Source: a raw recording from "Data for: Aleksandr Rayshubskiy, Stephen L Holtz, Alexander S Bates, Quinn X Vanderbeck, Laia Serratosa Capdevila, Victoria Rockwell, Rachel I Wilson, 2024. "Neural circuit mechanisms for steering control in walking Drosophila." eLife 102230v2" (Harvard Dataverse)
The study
The authors examine neural circuits that control steering in walking Drosophila. This part of the deposit holds 177 two-photon trials of the central complex from four experimental and four control flies.

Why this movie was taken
It is one trial of experimental fly 17, not chosen for what it shows. Folder and file names suggest GCaMP6f (brighter when calcium rises) in E-PG compass neurons, and the ATP-gated channel P2X2 in P-EN1 neurons, so that pump puffs, presumably of ATP, would activate P-EN1; controls lack the P-EN1 driver. All this is inferred. Top: green, channel 1 (GCaMP6f); magenta, red detector, source unknown. Bottom: green dF/F of the same field, black-red-yellow-white for 0 to 2.2; F is each pixel's 20th percentile. Inferred puffs at 15.9, 32.0 and 52.5 s; dose and site unrecorded. 250 frames, 0.2421 s each, 0 to 60.5 s. Each frame averages 3 volumes of 16 planes (nominal step 4 µm), so depths overlap. Spatially smoothed, no motion correction: brain movement can change dF/F, and dim areas are noisy. The neuropil is not named (possibly the ellipsoid body, seen obliquely); orientation and pixel size are unknown. Walking is not shown.

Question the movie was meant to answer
Does the level or position of calcium signal in the labelled neurons change over the trial, and does any change relate to the puffs?

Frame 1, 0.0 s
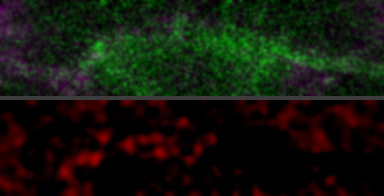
The labelled cells are probably E-PG compass neurons, whose GCaMP6f fills an arched neuropil that tapers on one side into a thinner tract. In other work, E-PG neurons tile the ellipsoid body and hold a single "bump" of activity that encodes the fly's heading. Recurrent excitation and broad inhibition sustain this bump. E-PG neurons also drive P-EN neurons in the protocerebral bridge; P-EN neurons combine that input with turning signals and project back to the ellipsoid body with an offset, pushing the bump around as the fly rotates. If P-EN1 neurons here carry P2X2, a puff of ATP should depolarise them directly, so any E-PG response would come through the circuit, perhaps as a jump of the bump.

At this moment, about 16 s before the first inferred puff, the population sits near its baseline. Weak, patchy dF/F runs along the arch on the side away from the tract, and no compact bump stands out. The flank leading into the tract has the strongest raw fluorescence yet almost no dF/F, so its brightness probably reflects indicator or membrane density rather than a calcium rise. The faint patches may be weak activity, but similar ones lie outside the arch, so noise could explain them.

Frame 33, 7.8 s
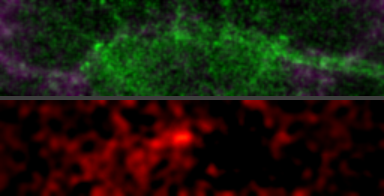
The E-PG population is active on its own, in brief local calcium rises, well before the first inferred puff. A compact patch lights up at the crown of the arch by 0.5 s, peaks near 1.2 dF/F at 0.7 to 1.0 s and has faded by 1.5 s. After weak signal on the flank away from the tract at 5.1 s, a second patch, near 0.9, forms on the tract side of the crown and upper shoulder at 6.1 s. Activity then slips back across the crown by 7.3 s and reaches about 0.8 there at 7.8 s, with weaker signal spreading down the far flank.

This fits a weak heading bump drifting back and forth around the crown. In other work, bump amplitude and position change as the fly moves and turns, but walking is not shown here. The near-silence between peaks argues against a steadily tracked bump, and overlapping depths could hide part of it. Only the deep part of the tract-side flank stays low throughout. Any puff effect must exceed this spontaneous variation.

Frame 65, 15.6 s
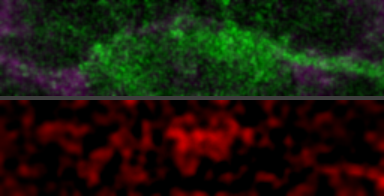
The E-PG population produces its strongest and longest spontaneous activity so far, still before the first inferred puff. The crown patch nearly fades by 9.0 s. A broad patch then peaks at 10.4 s on the tract side of the crown, near 1.2 dF/F, dips by 10.9 s, and grows again to about 1.3 at the crown itself by 11.9 s. As it grows, cells on the flank away from the tract join in, and by 12.9 s only weak signal on that flank remains. Activity reappears at the crown by 13.6 s, moves to the tract-side shoulder by 14.3 s, and spans crown and shoulder, more weakly, at 15.6 s.

GCaMP6f usually decays within about a second, so the two peaks probably reflect repeated bouts of firing. The drift away from the tract and back fits a weak bump following turns in both directions, though separate local events could look similar. The tract-side flank's earlier darkness need not mean silence: dF/F is zeroed to each pixel's own low values, so frequent activity would be hidden. Its raw brightness may therefore include calcium, not just indicator density.

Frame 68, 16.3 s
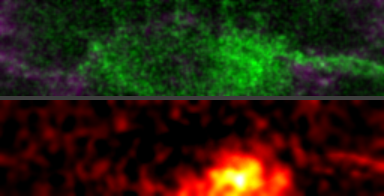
The E-PG population switches abruptly to strong calcium activity in a new sector, just after the first inferred puff at 15.9 s. At 15.8 s activity condenses at the crown, above 1 dF/F, rather than continuing toward the tract side, which weakens the earlier reading of a drifting bump. It is fading there by 16.0 s. At 16.3 s a broad patch above 2 dF/F fills the deep part of the tract-side flank, where raw GCaMP6f also brightens, while the crown falls quiet.

With no clear activity crossing the gap, this looks like a jump. In other work, locally exciting P-EN neurons through P2X2 moves the bump, and activating P-EN neurons evokes calcium rises in E-PG neurons (PMC5440168); here P-EN1 probably excites E-PG neurons in that sector while ring inhibition silences the old one. One puff cannot exclude a spontaneous jump. Sideways tissue displacement cannot explain it, since fixed landmarks shift by no more than about 1% of the arch's width. This flank was therefore not chronically near maximal activity, at least in its deep part.

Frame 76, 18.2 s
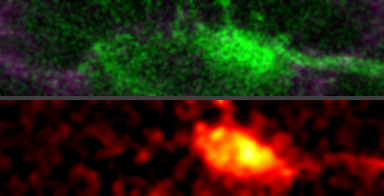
The E-PG response to the first puff peaks within about a second, then activity moves off to neighbouring cells. Calcium in the deep tract-side flank climbs past the top of the dF/F scale by 17.0 s and declines through 17.5 s. Weaker activity spreads along the arch's deep edge toward its middle, peaking at 17.0 to 17.3 s, probably from more columns being recruited. The tract and small spots above the arch brighten with it, so they probably contain neurites of the same active cells. Meanwhile raw GCaMP6f at the crown sinks slightly below its resting level, as expected if inhibition silences those cells.

By 18.0 s the deep signal has largely collapsed, and a weaker band lies higher on the flank. At 18.2 s a compact patch near 2 dF/F occupies the tract-side shoulder, a thin process above it brightens, and the tract is dimmer. Different E-PG neurons have probably taken over, as if the bump is moving back toward the crown. Fading P-EN1 drive as ATP clears could release it, but turning signals or network dynamics could also move it.

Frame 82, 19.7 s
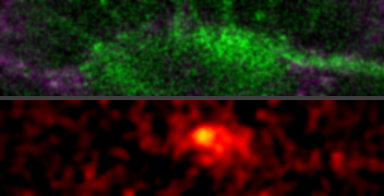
The E-PG population settles from its strong post-puff state into a weaker, persisting patch that edges toward the crown. Calcium on the tract-side shoulder drops from about 2 to just over 1 dF/F by 18.5 s, and the tract dims. A drop this fast, near the limit of GCaMP6f decay, suggests that those cells nearly stopped firing. Crown cells rise over the same period, so activity is passed on rather than simply lost. Moderate activity then persists, weakest near 19.2 s, before a small focus rises to about 1.3 dF/F on the crown side of the shoulder at 19.7 s.

The move supports the earlier idea of a return toward the crown, but it is not smooth: the peak shifts crownward at 18.7 to 19.0 s, back at 19.2 to 19.4 s, then crownward again. The thin process above brightens mainly when the mid-shoulder is the peak, so it probably belongs to those cells. Recurrent excitation probably helps sustain the patch now, but lingering P-EN1 drive or turning signals remain possible.

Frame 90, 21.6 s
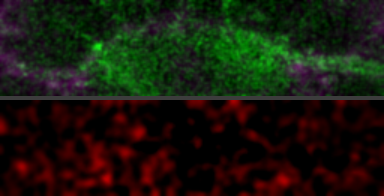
The E-PG population loses its compact bump and returns to a diffuse, near-baseline state about 5 s after the first puff. Activity on the crown side of the tract-side shoulder makes one last rise, to about 1.4 dF/F at 19.9 s, and reaches into the crown. It halves by 20.4 s and is barely above the background by 20.7 s. The patch therefore returns only as far as the crown's edge before it fades. The speed fits these cells nearly ceasing to fire, with GCaMP6f then decaying passively.

Any recurrent excitation did not hold the patch for long. Lost P-EN1 drive, inhibition or a change in the fly's behaviour could explain the collapse. By 21.6 s weak, patchy signal lies mostly along the flank away from the tract, much as at the start. It could be a faint bump there, but similar patches lie outside the arch. The shoulder's remaining raw brightness with almost no dF/F probably reflects mainly resting indicator fluorescence.

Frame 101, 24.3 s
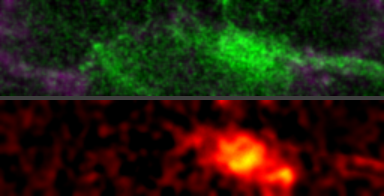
The E-PG population forms a strong bump again, now without a puff: this is about 8 s after the first and 8 s before the second. The cells stay near baseline until about 22.8 s. A faint calcium rise then gathers in the deep tract-side flank by 23.3 s and reaches roughly 0.6 dF/F at 23.8 s. By 24.3 s it has grown to about 1.5, centred higher toward the shoulder, with a second focus deeper near the tract and a weaker fringe toward the crown. Raw GCaMP6f brightens there too.

The slow start and steep rise suggest recurrent excitation amplifying a weak input, perhaps as the fly began moving or turning. The centre climbs from deep to shallower cells as it grows, as after the puff, so that order does not need P-EN1 stimulation. The deep flank itself stays weak, averaging below 0.5 against about 2.2 after the puff, with most of this bump's calcium in shallower cells. This sector can thus activate without a puff, which makes the earlier jump weaker evidence for P-EN1 drive, although its tight timing and far larger deep response still favour it.

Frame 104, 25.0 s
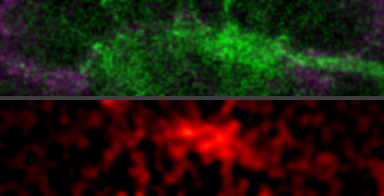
The spontaneous E-PG bump weakens and moves toward the crown. Through 24.5 s the cells stay near 1.4 dF/F, while the active patch extends crownward. By 24.8 s the deep focus near the tract is gone and the peak is only about 1, on the crown side of the shoulder. At 25.0 s a weak band, slightly below 1, reaches the crown. Trailing cells on the lower shoulder fall by two thirds between 24.5 and 25.0 s, cells on the crown side of the shoulder hold, and crown cells more than double from a low level.

Falling activity behind and rising activity ahead is what a turning signal through P-EN neurons would produce, with recurrent drive failing at the trailing edge. The post-puff bump moved the same way, so that movement need not reflect ATP clearing. The sharpest drop, on the lower shoulder, is near the limit of GCaMP6f decay, so those cells probably stopped firing almost at once.

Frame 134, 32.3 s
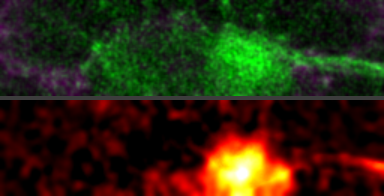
The E-PG population moves to strong activity in the deep tract-side flank for the second time, within about 0.3 s of the second inferred puff. Before it, the spontaneous bump completes its move: the crown side of the shoulder peaks near 1.5 dF/F at 25.3 s, then wanes into weak crown activity by 26.2 s and baseline at 27.2 s. A new bump rises there by 27.7 s, holds at up to 1.6 until 28.9 s, along with thin processes above, and is weak again by 29.9 s. The network is nearly silent until a faint rise at 31.8 s. At 32.1 s, in the frame that spans the puff, a patch of about 1.2 lights the tract-side shoulder. By 32.3 s the deep flank exceeds 2, raw GCaMP6f brightens with it, and the crown is quiet.

The shoulder patch probably began spontaneously, since activity was already rising before the puff and no such patch accompanied the first one. This time the bump may therefore have been pulled into the deep sector from next door rather than across a gap. Both puffs ended in the same sector, which strengthens the case for local P-EN1 drive, probably with inhibition quieting other E-PG neurons.

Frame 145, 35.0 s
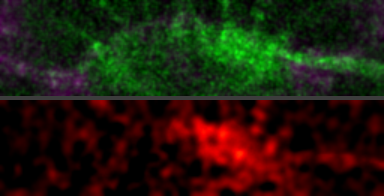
The E-PG population repeats the sequence seen after the first puff: strong deep activity, a shift to shallower cells, then fading. Calcium in the deep tract-side flank peaks beyond the dF/F scale at 32.8 s, about 0.8 s after the inferred puff, and stays high through 33.5 s. The tract and fine processes above brighten too, as expected if they hold neurites of the active cells, and weaker activity again spreads along the deep edge toward the arch's middle.

At 33.8 s a compact bump at or beyond the top of the scale occupies the lower shoulder, matching the one near 2 that followed the first puff, and at 34.0 s it is still near 1.9. At 34.5 s an elongated band of about 1.2 spans the shoulder toward the crown, and by 35.0 s it is mostly below 0.9. Waning P-EN1 drive as ATP clears could release the bump, with recurrent excitation too weak to hold it. The spontaneous bump at 24 to 25 s climbed the same way, however, so ordinary network dynamics or a turn could also explain the shift. The deep activity runs out of the imaged field.

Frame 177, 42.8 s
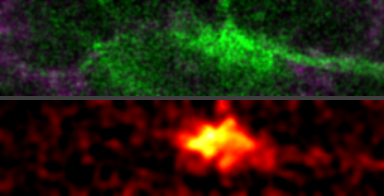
The E-PG population builds two strong bumps without a puff, both sweeping from the tract-side flank toward the crown, with weaker shoulder activity between them. Remaining activity first slips back into the deeper flank at 36.2 s and lingers there faintly. From 37.9 s it grows upward: calcium rises in the deep and lower flank at 38.1 to 38.4 s, nears 2 dF/F across the shoulder at 38.6 to 38.9 s as the tract brightens, and is concentrated on the crown side by 39.4 s, after the lower shoulder has gone quiet. It falls to about 1.1 by 40.1 s and below 0.8 by 41.5 s. A second bump, already near 1.9 at 42.5 s across the shoulder, again shifts its peak crownward by 42.8 s.

Leading cells rise as trailing cells fall, as expected if turning-driven P-EN input pushes the bump. The network's gain also rises and falls; in other work, bump amplitude varies with turning speed (PMC5440168). Raw GCaMP6f brightens both times, and fixed landmarks hold still. These peaks weaken size as evidence for P-EN1 drive; the puff responses stand out more by their timing and deeper location.

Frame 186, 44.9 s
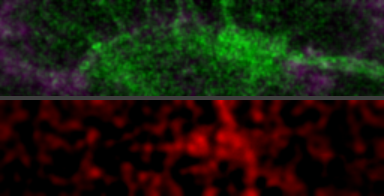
The E-PG bump shifts toward the crown, then slips back and collapses, with no puff for more than 10 s. By 43.2 s cells on the tract side of the shoulder have quietened, while a compact group toward the crown holds near 1.9 dF/F through 43.5 s and crown cells gain a little. That group slips to about 1.6 by 43.7 s. By 44.2 to 44.5 s the signal has flattened to a broader patch peaking near 1.1, because mid-shoulder cells rise again while the crown side falls. By 44.9 s only traces near 0.6 remain at the shoulder and in the thin process above it.

The outward and return shifts fit a small turn one way and back, read through P-EN neurons, with ring-neuron inhibition probably trimming the bump to its most strongly driven cells. Losing about half the signal over roughly 0.7 s fits cells firing little, with GCaMP6f decaying. Raw brightness persists on the tract side of the shoulder despite little dF/F, so it probably reflects mostly resting indicator. Again the network does not hold its peak, so its gain seems to fluctuate with an unseen drive, perhaps walking.

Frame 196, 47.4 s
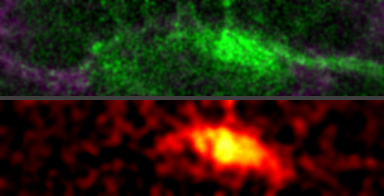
The E-PG population falls almost silent, then rebuilds a strong bump on the tract-side shoulder, still about 5 s before the third inferred puff. A brief flare there reaches roughly 0.9 dF/F at 45.4 s and fades to near baseline by 46.2 to 46.7 s. At 46.9 s calcium rises across the shoulder at once. At 47.1 s the strongest cells are on the lower flank, near 1.2, with a small focus deeper beside the tract; by 47.4 s the peak is back in mid-shoulder, near 1.8, with a weaker fringe toward the crown and down the flank. The thin process above lights up again, supporting its link to these cells.

The bump re-forms within the sector it last occupied, with its centre briefly displaced toward the deep side. Steady sensory input could restore it here, or cells firing below detection could keep the heading until recurrent excitation amplifies it as drive returns, perhaps with walking. Raw GCaMP6f brightens on the shoulder with the dF/F. This repeated activation makes the shoulder a poor marker of any puff effect.

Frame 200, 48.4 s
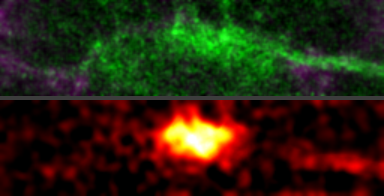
The E-PG bump travels again, now farther and without losing strength. Over about a second it moves from mid-shoulder toward the crown. By 47.6 s calcium reaches about 2 dF/F and spreads crownward; by 48.1 s crownward cells peak near or beyond the top of the scale as the tract-side flank falls quiet. At 48.4 s the bump remains near 2 at the crown's edge. As in the earlier crownward shifts, leading cells rise as trailing cells drop, as expected if turning-driven P-EN input pushes the bump and recurrent excitation with inhibition keeps it compact.

The thin process above mid-shoulder dims, though unevenly, while fine processes nearer the crown brighten, consistent with neighbouring columns taking over. These landmarks barely move, so brain movement is unlikely to explain the whole shift. The tract brightens modestly although the deep flank is quiet, so its signal is not specific to deep cells. This puff-free peak shows that amplitude alone cannot identify P-EN1 drive.

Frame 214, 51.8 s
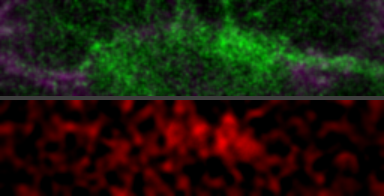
The E-PG bump stays strong around the crown for about three seconds, then collapses just before the third inferred puff. It first slips back toward the tract side, weakening to about 1.6 dF/F by 49.3 to 49.6 s and trailing down the shoulder at 50.1 s. By 50.5 s crown cells peak at the top of the scale while the shoulder falls quiet, and weaker activity spills past the crown onto the far flank until 51.3 s. At 51.3 s two foci near 1.7 remain, probably neighbouring columns, and a thin process above the crown focus is bright, so it likely belongs to those cells.

This back-and-forth fits opposing turning signals through P-EN neurons, and recurrent excitation probably helps sustain the bump. By 51.8 s only traces near 0.6 remain. That drop is fast for GCaMP6f decay, so firing probably stopped abruptly. Raw signal persists on the tract-side shoulder without matching dF/F, as expected from its higher resting fluorescence.

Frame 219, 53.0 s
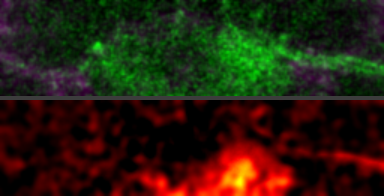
The E-PG population jumps to the deep tract-side flank for the third time, within about half a second of the third inferred puff. Beforehand, weak activity persists across the crown and shoulder, reaching about 0.9 dF/F, and it is still there at 52.7 s. By 53.0 s it has vanished, while deep cells reach about 1.5 and raw GCaMP6f brightens with them, with no intermediate position seen.

Three puffs have now met different starting states, a crown bump, a shoulder patch and this weak spread, yet each was followed at a similar delay by activity in the same sector. This strongly favours a puff-linked effect, probably P-EN1 driving local E-PG neurons while inhibition silences the crown. One trial without its controls cannot prove P2X2 is responsible. A weaker fringe extends along the deep edge toward the arch's middle, perhaps from additional recruited columns; so far it has appeared only after puffs. The thin line along the tract is probably calcium in neurites, since tract signal has risen with deep activity after every puff and fixed landmarks hold still.

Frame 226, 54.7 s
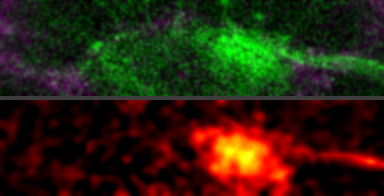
The E-PG population repeats the post-puff sequence a third time: deep cells surge, then activity passes to shallower neighbours. Calcium in the deep tract-side flank exceeds the dF/F scale by 53.2 to 53.5 s, up to about 1 s after the inferred puff, and the tract and small spots above brighten too. The crown again sinks slightly below its resting raw level, consistent with inhibition. By 53.9 s the peak has shrunk but is still deep. From 54.2 to 54.7 s it climbs through overlapping positions to the shoulder, holding near 1.5, with a fringe toward the crown as the deep edge quietens and raw GCaMP6f shifts with it.

The outward jump took no more than one frame, whereas this return is graded. It begins about 2 s after each puff, which fits P-EN1 drive waning as ATP clears. Alternatively, in other work flies steer to correct a displaced bump, and such a turn could move it back through P-EN neurons; walking is not shown. Spontaneous bumps have climbed the same flank in the same order, so the return need not be specific to puffs.

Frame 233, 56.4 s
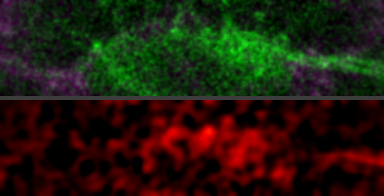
The E-PG bump stalls on the tract-side shoulder and fades there, about four seconds after the third inferred puff. Calcium falls from about 1.5 dF/F to 1.0 by 54.9 s, recovers to about 1.3 at 55.2 s, then declines to roughly 0.8 by 56.1 s. The quick dip and rebound probably reflect brief changes in firing, since fixed landmarks hold still; the slower decline fits falling firing that recurrent excitation no longer offsets. The thin process above mid-shoulder brightens at 55.4 s, again consistent with belonging to these cells.

By 56.4 s weak activity, near 0.7, spans shoulder and crown, roughly the sector active before the puff. The network may be regaining its earlier heading, although no compact bump crosses to the crown, and these small foci are only modestly above noise. Each post-puff response has now weakened within about five seconds, but unprompted bumps also collapse this fast, so the fading need not reflect ATP clearing.

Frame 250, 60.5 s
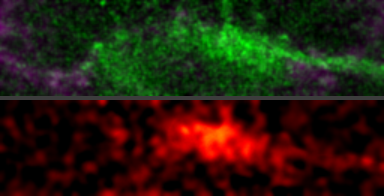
The E-PG population falls nearly silent, then re-ignites a bump across the tract-side shoulder and crown, about 7 s after the third inferred puff. The weak activity at 56.4 s is gone by 57.1 s. Only a faint deep-flank signal, near 0.7 dF/F, appears around 57.8 to 58.3 s, too weak to call a return to the puff-linked sector. After near-silence at 59.0 s, calcium rises within two frames to about 1.6 at 60.0 s, with a weaker tail down the flank, and raw GCaMP6f brightens along the shoulder. By 60.5 s it is about 1.1 and the tail has faded while crown cells hold, and the thin process above lights up.

The bump reappears in much the same sector as before the puff, so the displacement was probably temporary, with sensory input or subthreshold activity restoring the location as drive returned. Tail cells quieten first, as in the earlier crownward shifts. Across the trial, the repeatable puff-linked effect is the move to the deep flank, rather than bump strength or fading.

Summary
The labelled cells are probably E-PG compass neurons. In other work, recurrent excitation and broad inhibition sustain one activity bump there, and turning-driven P-EN input moves it. Here GCaMP6f first showed brief, modest activity near the crown of the arch (0.7, 6.1 and 10.4 to 11.9 s). After each inferred puff (15.9, 32.0, 52.5 s), activity appeared in the deep tract-side flank by 16.3, 32.3 and 53.0 s and peaked about a second after the puff, as the crown fell quiet. It then shifted to shallower neighbours and weakened within about five seconds. Between puffs, bumps formed and collapsed spontaneously on the tract-side shoulder, and several swept crownward (23.8 to 25.3, 38.1 to 39.4, 47.4 to 48.4 s). Crown activity lasted until about 51.3 s, and a bump re-formed across shoulder and crown by 60.0 s. P-EN1 drive probably displaced the bump, while an unseen drive, perhaps walking, set its strength. Fixed landmarks moved by no more than about 1% of the arch's width, so sideways brain movement does not explain these changes; small depth shifts remain possible.

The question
Largely answered for this fly. Level and position both change, and position relates best to the puffs. The deep flank averaged over 2 dF/F after all three puffs and never above 0.6 otherwise, although activity began at the crown, on the tract-side shoulder, and weakly across both. Two other trials of the same fly show the same deep response after all six of their puffs, even from the opposite flank. Single trials from two control flies without the P-EN1 driver show spontaneous bumps but no consistent rise after 17 puffs. This favours P-EN1 drive over a mechanical effect. Peak level is a poor marker: puff-free bumps around 48.1 and 50.5 s also reached the top of the scale, and fading was equally fast without puffs. Puff times and cell identities are inferred, walking is unseen, and the other controls were not examined.

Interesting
1. The move outward took one frame or less, while the return after each puff was graded (for example 53.9 to 54.7 s). Spontaneous bumps climbed the same flank in the same order, so the return may be ordinary turning input through P-EN neurons rather than correction or ATP clearing. The difference is clear; the cause is a guess. Test: align bump position with walking, and repeat with P-EN output silenced.

2. Bumps repeatedly vanished and re-formed in overlapping cells (38.9, 42.8, 47.4 s). The network may keep heading below GCaMP6f detection, or sensory input may restore it. Recurrence is clear; a memory is uncertain. Test: record E-PG voltage during silent periods, in darkness.

3. After 16 s, strong activity stayed between the crown and the deep tract-side flank. Another trial of this fly shows strong activity on the opposite flank, so those cells can be seen, and the fly probably held a narrow heading range here. Confidence is moderate, since overlapping depths limit mapping and the planes may differ between trials. Test: analyse separate planes around the whole ring with tracked heading.

